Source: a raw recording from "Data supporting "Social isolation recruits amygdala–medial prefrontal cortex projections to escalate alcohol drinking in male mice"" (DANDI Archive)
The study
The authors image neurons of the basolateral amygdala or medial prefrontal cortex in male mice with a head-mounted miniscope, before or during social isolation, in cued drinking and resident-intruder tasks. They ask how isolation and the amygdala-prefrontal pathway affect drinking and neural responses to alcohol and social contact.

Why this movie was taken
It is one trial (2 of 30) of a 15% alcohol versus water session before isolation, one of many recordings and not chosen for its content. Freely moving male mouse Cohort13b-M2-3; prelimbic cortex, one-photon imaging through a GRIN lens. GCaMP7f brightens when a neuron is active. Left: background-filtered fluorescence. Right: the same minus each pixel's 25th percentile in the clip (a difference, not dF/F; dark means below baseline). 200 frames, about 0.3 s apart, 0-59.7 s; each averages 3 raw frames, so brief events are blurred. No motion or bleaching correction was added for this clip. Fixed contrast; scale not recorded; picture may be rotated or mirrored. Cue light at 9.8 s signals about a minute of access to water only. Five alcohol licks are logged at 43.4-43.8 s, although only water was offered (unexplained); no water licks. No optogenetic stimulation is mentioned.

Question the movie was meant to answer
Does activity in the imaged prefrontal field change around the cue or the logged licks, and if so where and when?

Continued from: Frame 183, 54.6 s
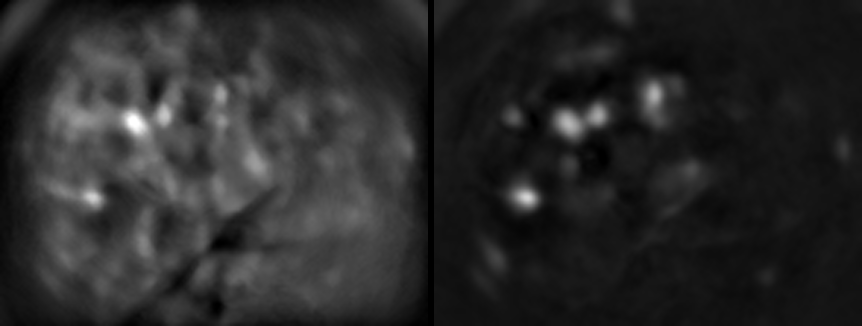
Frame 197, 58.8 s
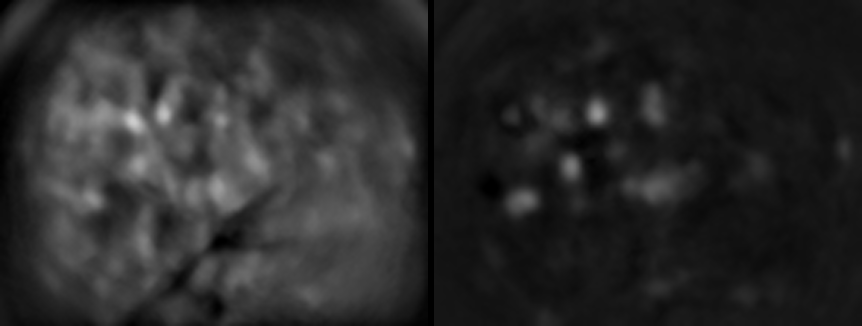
Firing shifts once more and mostly subsides 11 to 15 s after the licks. The middle neuron drops quickly between 55.2 and 56.1 s, while its inner neighbour brightens slightly to about 56.7 s and largely holds, so the two are firing independently. A cell below them, faint at 54.6 s, strengthens until about 57 s, probably through a burst of spikes, then slowly dims.

Across the field, the upper part of the bright pair fades as the lower part briefly catches up around 56 s, favouring overlapping neurons over a soma and its dendrite. The marginal neuron wanes and its signal widens away from its former peak by 58.2 s, so a neighbour may be starting. The adjacent patch, where the older marginal cell was active around the licks, falls below baseline, probably because that cell has gone quiet, with a filtering halo or movement adding to it.

A broad patch above the vessel, pale since about 54.6 s, brightens abruptly from 58.2 s, but so do faint distant signals in the same frame, so tissue shift may contribute.

Across this trial, firing keeps turning over in selected cells, with no clear field-wide change at the cue or licks.

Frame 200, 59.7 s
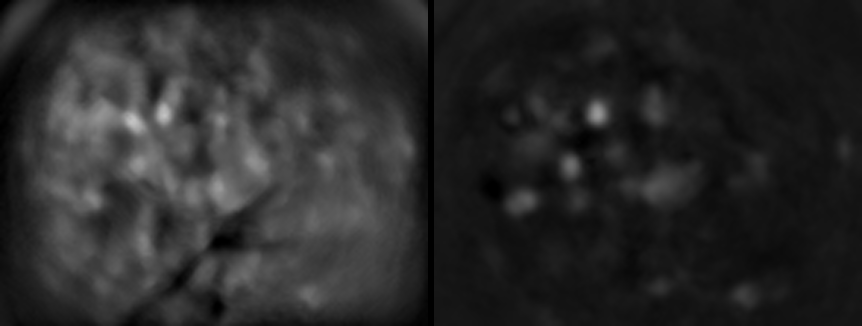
Firing keeps subsiding in the cells that were active, while one new neuron starts 16 s after the licks, so the trial ends in the same turnover it began with. The inner neighbour holds its brightness, so it is probably still spiking enough to offset calcium clearance. The cell below it dims slightly, and the overlapping pair across the field fades more clearly, along with the marginal neuron.

Beyond the vessel, a faint signal gathers into a compact, soma-sized spot by 59.4 s and is brighter at 59.7 s, probably a neuron beginning a burst. This makes real firing likelier for at least one of the faint distant signals I linked to tissue shift at 58.8 s. A second faint spot nearby brightens briefly and fades, so it remains uncertain.

The broad patch above the vessel dims and spreads sideways but persists, which fits blurred light from out-of-focus or overlapping cells better than a momentary shift. None of these changes can be tied to the cue or licks, and one trial cannot exclude a weak or selective response.

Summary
In prelimbic cortex, spiking lets calcium into neurons, where GCaMP7f binds it and brightens. Rises take about 2 s and fades usually halve in about 4 s, several times slower than this indicator can fall (about 0.3 s in fly neurons [PMC10060165]), so a bright cell fired recently but need not still be firing. Throughout this minute a sparse set of cells was active, and its membership kept changing. Before the cue, firing passed between scattered neurons (0–9.0 s). Around the cue a few cells brightened, one of them already rising at 9.6 s, and several neighbours were active together by 13.5 s. They then diverged, with one saturating the display from 14.4 s. Activity ebbed by 28.2 s and resumed in touching cells at 29.7–31.2 s. Two distant neurons rose from 40–41 s, and three more started together at 42.9 s, before the licks. Firing then passed among three neighbours (48–54.6 s) and mostly subsided. Some dark patches were cells returning to rest; others were partly filtering halos or tissue movement.

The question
The movie answers this only partly. Neither summed activity nor the number of cells starting to fire rises at the cue or licks; summed activity dips slightly after the cue. After the cue, an oval cell starts climbing at 9.9–10.2 s and a triangular one brightens by 10.5 s. Yet the oval cell starts again near 29 s and 46.5 s with no cue, and the triangular one bursts about every 2–3 s from 20 to 32 s. Around the licks, the clearest rises begin at 42.9 s, half a second early, so they fit approach or preparation better than a lick response. After the licks, only a central and a far cell rebound, modestly, at 44.7–45.0 s. Chance remains plausible. In other work, reward cues excite some dorsomedial prefrontal neurons and inhibit others [PMC8277349], which a field average could hide. One trial, with averaged frames, uncorrected movement and unexplained alcohol licks, cannot establish or exclude a selective response.

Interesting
First, the oval cell is active four times (peaking near 0.3, 14, 37 and 51 s) and turns dark between the first three. Its fall exceeds any halo, which measures about 2–6% of a bright cell's signal, so the dark is real quiet; it looks deep because the cell is active for most of the clip, raising its 25th percentile. Whether inhibition ends each episode is unknown; manipulating local interneurons would test it.

Second, the oval cell and the chain neuron below it are active together twice, near 14–16 s and 33–37 s, but the oval cell's last episode lacks that partner. Optional shared input could do this, as could chance. Comparing pair correlations across all 30 trials with time-shuffled activity would tell, and two-photon imaging would limit light mixing.

Third, fades of several seconds occur in nearly every cell here and, by the same measure, halve in 2.4–3.0 s in three other trials, one from this mouse. Tapering spike trains, calcium buffering or strong calcium loading could each cause this. So the chain neuron's brightness from 33 to beyond 40 s does not by itself show persistent firing. Simultaneous electrophysiology would separate these.

